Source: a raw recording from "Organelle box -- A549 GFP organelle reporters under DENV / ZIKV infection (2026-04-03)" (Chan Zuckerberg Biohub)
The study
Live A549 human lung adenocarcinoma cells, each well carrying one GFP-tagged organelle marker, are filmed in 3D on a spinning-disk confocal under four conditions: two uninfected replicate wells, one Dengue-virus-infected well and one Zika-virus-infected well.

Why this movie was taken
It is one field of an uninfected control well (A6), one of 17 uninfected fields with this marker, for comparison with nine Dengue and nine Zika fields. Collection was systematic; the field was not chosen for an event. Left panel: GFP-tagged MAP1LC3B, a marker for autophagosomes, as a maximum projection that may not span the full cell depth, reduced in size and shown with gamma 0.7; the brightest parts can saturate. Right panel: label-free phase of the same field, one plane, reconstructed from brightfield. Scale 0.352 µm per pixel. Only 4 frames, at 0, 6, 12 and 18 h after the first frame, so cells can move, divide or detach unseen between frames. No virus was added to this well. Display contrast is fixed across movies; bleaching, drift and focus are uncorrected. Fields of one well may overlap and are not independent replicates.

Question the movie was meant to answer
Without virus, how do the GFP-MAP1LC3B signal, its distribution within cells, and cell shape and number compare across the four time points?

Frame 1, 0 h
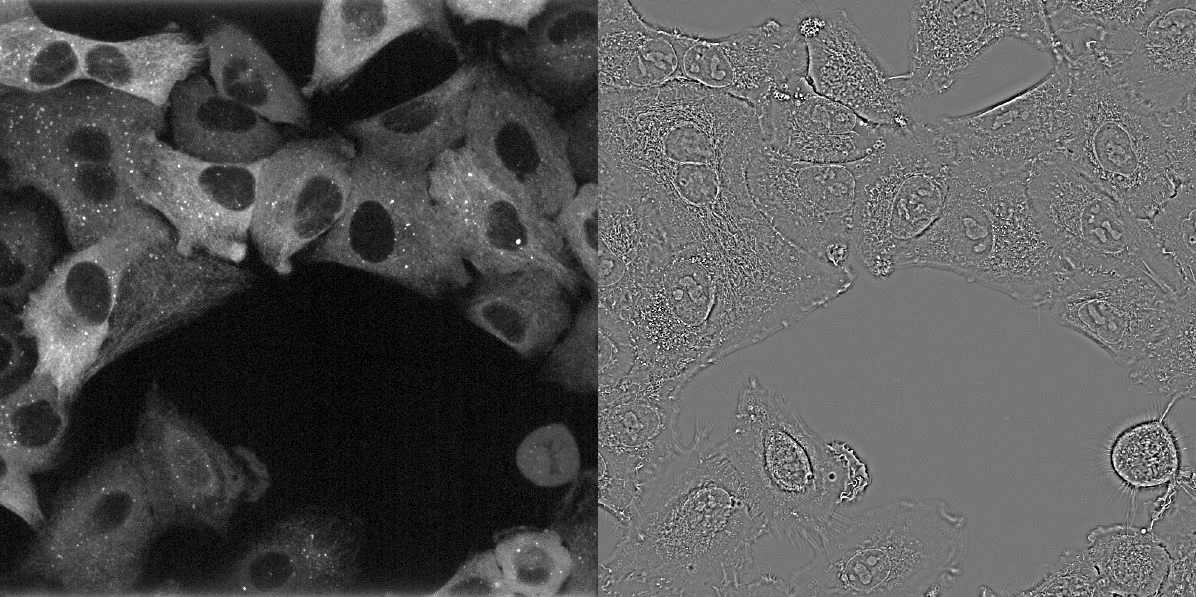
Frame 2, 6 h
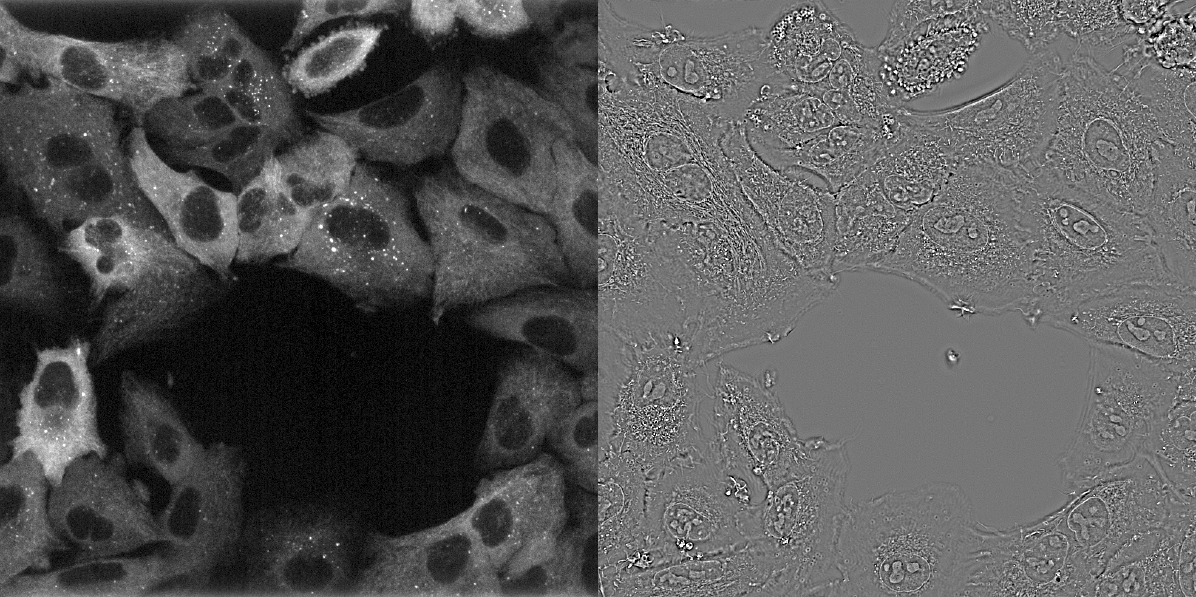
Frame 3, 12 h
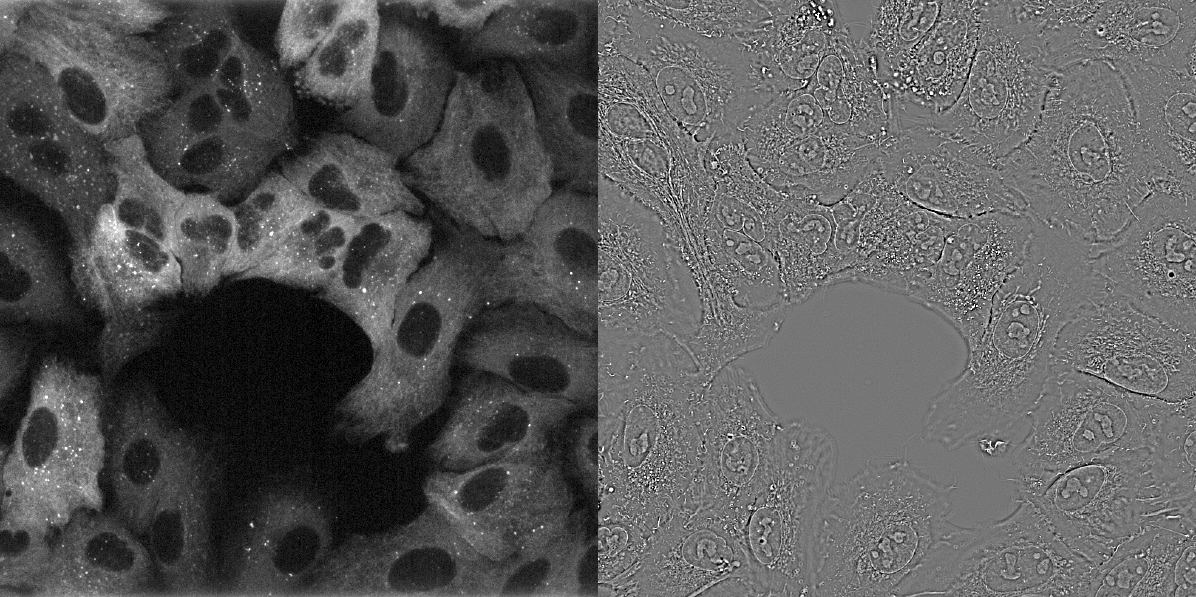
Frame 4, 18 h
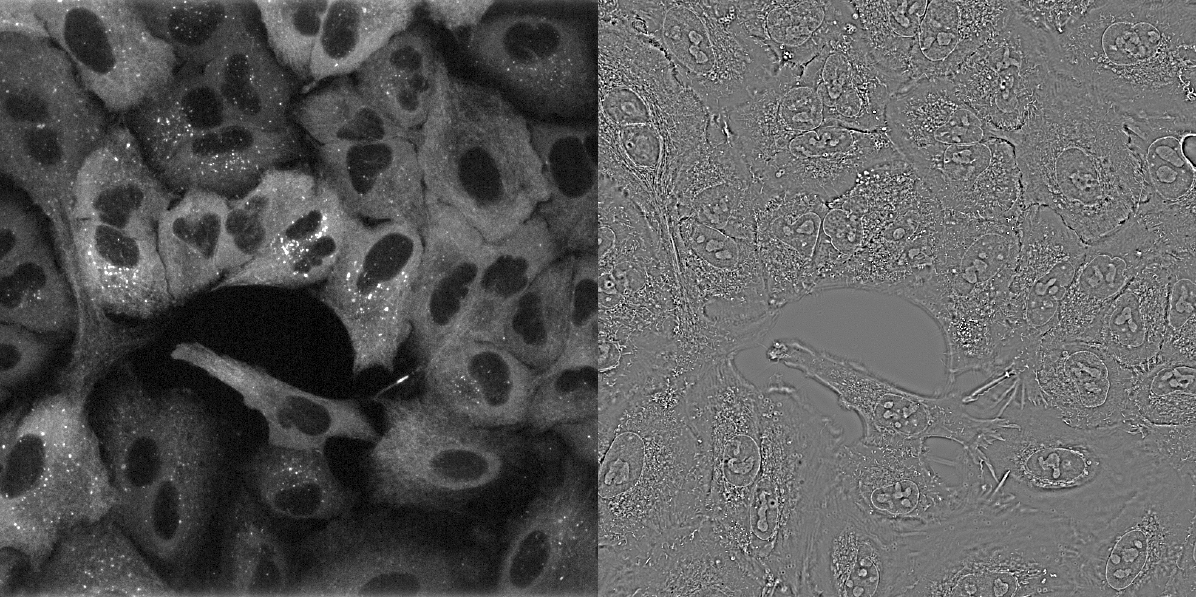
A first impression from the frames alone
Lobed, paired and fragmented nuclei become conspicuous in a virus-free field within hours. At 0 h most nuclei in this part of the sheet are single and oval. From 6 h several cells show multilobed nuclei, clusters of nuclei or a nucleus with a small separate body. By 12 and 18 h much of the upper margin has heart-shaped, paired or segmented nuclei, seen as areas of low LC3B signal. Chance overlap is unlikely because the pattern recurs. Known routes are failed cytokinesis, mitotic slippage or mis-segregation. Imaging light, reporter selection or ordinary A549 instability could contribute, and so could migration of already abnormal cells into view. It matters because flavivirus effects on nuclei or cell number would be judged against this control.

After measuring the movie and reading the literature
Misshapen nuclei are common in uninfected control cells
Lobed or broken-up nuclei are common in these virus-free lung cancer cells, but their apparent rise over 18 hours was clear in only one of four uninfected fields, was not significant in the label-free images of that field, and has an untested cause.

First, what could not be tested or went against the finding. No division was followed and there is no DNA or membrane marker, so the origin of the lobed nuclei is unknown. The rise was not seen from 0 to 18 h in any of three other uninfected fields (pooled 12/40 lobed, then 20/64). Scored blind in the phase panel alone, the main field went 2/13, 2/13, 5/17, 7/20 among readable nuclei, which is not significant (p=0.26), although several nuclei called lobed in GFP were unreadable in phase at later times.

What is seen. Heart-shaped, clover-shaped and segmented nuclei, and a nucleus with a small separate body, are present at the upper margin from 6 h. Of 17 main-field nuclei called lobed in GFP and readable in phase, 11 were confirmed there. The maximum projection could have produced some of the remaining six, because cytoplasm lying over a nucleus looks like a cleft; it cannot readily produce the 11. Frames are 6 h apart, so cells cannot be matched with certainty. Some clusters are neighbouring cells with a visible boundary, and the dim group held a lobed nucleus at 0 h.

Does it rise? In GFP, blind scoring gave 0/13, 9/20, 7/19 and 11/23, or 0/14 v 13/27 with missed nuclei added. Zero is too low: by hand about 1 of 19 interphase nuclei is clearly lobed at 0 h, or 3 of 19 with a touching pair. A repeat blind scoring agreed in 86 of 96 crops. So GFP supports a local rise in this one field, phase is inconclusive, and the field was picked because it seemed to change. Its first frame is low beside other uninfected fields (0/14 v 12/40, p=0.02; 1/19 by hand, p=0.13). I read the rise mainly as a low start moving to the common level.

Why are they lobed? Untested. In one or two places an oval nucleus gives way to neighbouring lobed ones by 6 h, which fits faulty divisions. Lobed nuclei are no smaller than oval ones, so recent division does not explain them all. Light damage could add to it (pooled six movies 20/85 v 62/153, p=0.01 ignoring clustering), but 12/40 elsewhere were lobed at the first frame.

What is known. A control cancer line with 17% aberrant nuclei is reported (PMC5870926), and misshapen nuclei after faulty mitosis are well described (PMC8035210). What remains new is a count for this line.

Use. Judge nuclear shape in infected wells against pooled uninfected fields, not this field's 0 h frame. The claim covers the four uninfected fields counted, not all 17.

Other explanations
1. Constant baseline, chance low first frame, selection of this field by the first reader for its change: about 45% as the whole account of the rise. For: 0 of 3 other uninfected fields rise from 0 to 18 h; phase p=0.26. Against: GFP 0/14 or 1/19 to 13/27; other uninfected fields pooled are somewhat higher at 6 and 12 h (8/28, 18/45, 24/50, 18/51).
2. Projection effect: cytoplasm above a nucleus in the maximum projection can look like a cleft. It may account for some calls (6 of 17 readable GFP-lobed nuclei not confirmed in phase), not for the 11 confirmed. The single phase plane can also miss clefts.
3. Light damage to mitosis: about 10% as the main cause. For: pooled six-movie rise 20/85 v 62/153 (p=0.01 ignoring clustering). Against: 12/40 lobed at 0 h elsewhere. No unimaged control, so untested.
4. Failed cytokinesis or slippage: may explain some cells; not testable without membrane stain. Boundaries separate several pairs.
5. Squeezing by the gap or crowding: about 10%; lobes also occur in sparse 0 h fields. Foreground cover rose in main from 0.70 to 0.91.
6. Migration of already abnormal cells into view: possible for some; cells not tracked.

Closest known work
Nearest: PMC5870926, opened in passages: 17% aberrant nuclei in control Hs700T cells, 86% after KPNA7 loss. Same: a baseline of aberrant nuclei in an untreated cancer line. Differs: pancreatic line, fixed cells, lamin stain.
PMC8035210, opened in passages: live tracking of newborn cells with misshapen or multiple nuclei after CENP-E inhibition. Differs: drug-induced, origin seen.
PMC6199859, opened in passages: A549; a significant polynucleated fraction with staurosporine, not in untreated cultures. Differs: does not score lobing.
PMC10620154, opened in passages: strong 488 nm light prolongs mitosis in RPE1. Differs: frames every 3 min.
PMC4891019, opened in passages: cytokinesis regression after chrysotile in LC-HK2 and RPE-1. Differs: treated.
PMC13325660, not opened (abstract): spontaneous multipolar mitosis.
What is left as new: only a count for this reporter line; no new mechanism.

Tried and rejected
Phase-only blind scoring: did not reproduce a significant rise (2/13 to 7/20, p=0.26). Rise in other uninfected fields: not found, 12/40 v 20/64. Size test for fresh daughters: lobed nuclei are not smaller. Automatic segmentation alone: merged neighbours and caught gaps. Diagnostic multipolar mitosis: 0 in ten zooms (not all ten are certain mitoses). ZIKV+DENV pooled 8/31 v 29/62: p=0.07, not pursued as a virus effect.

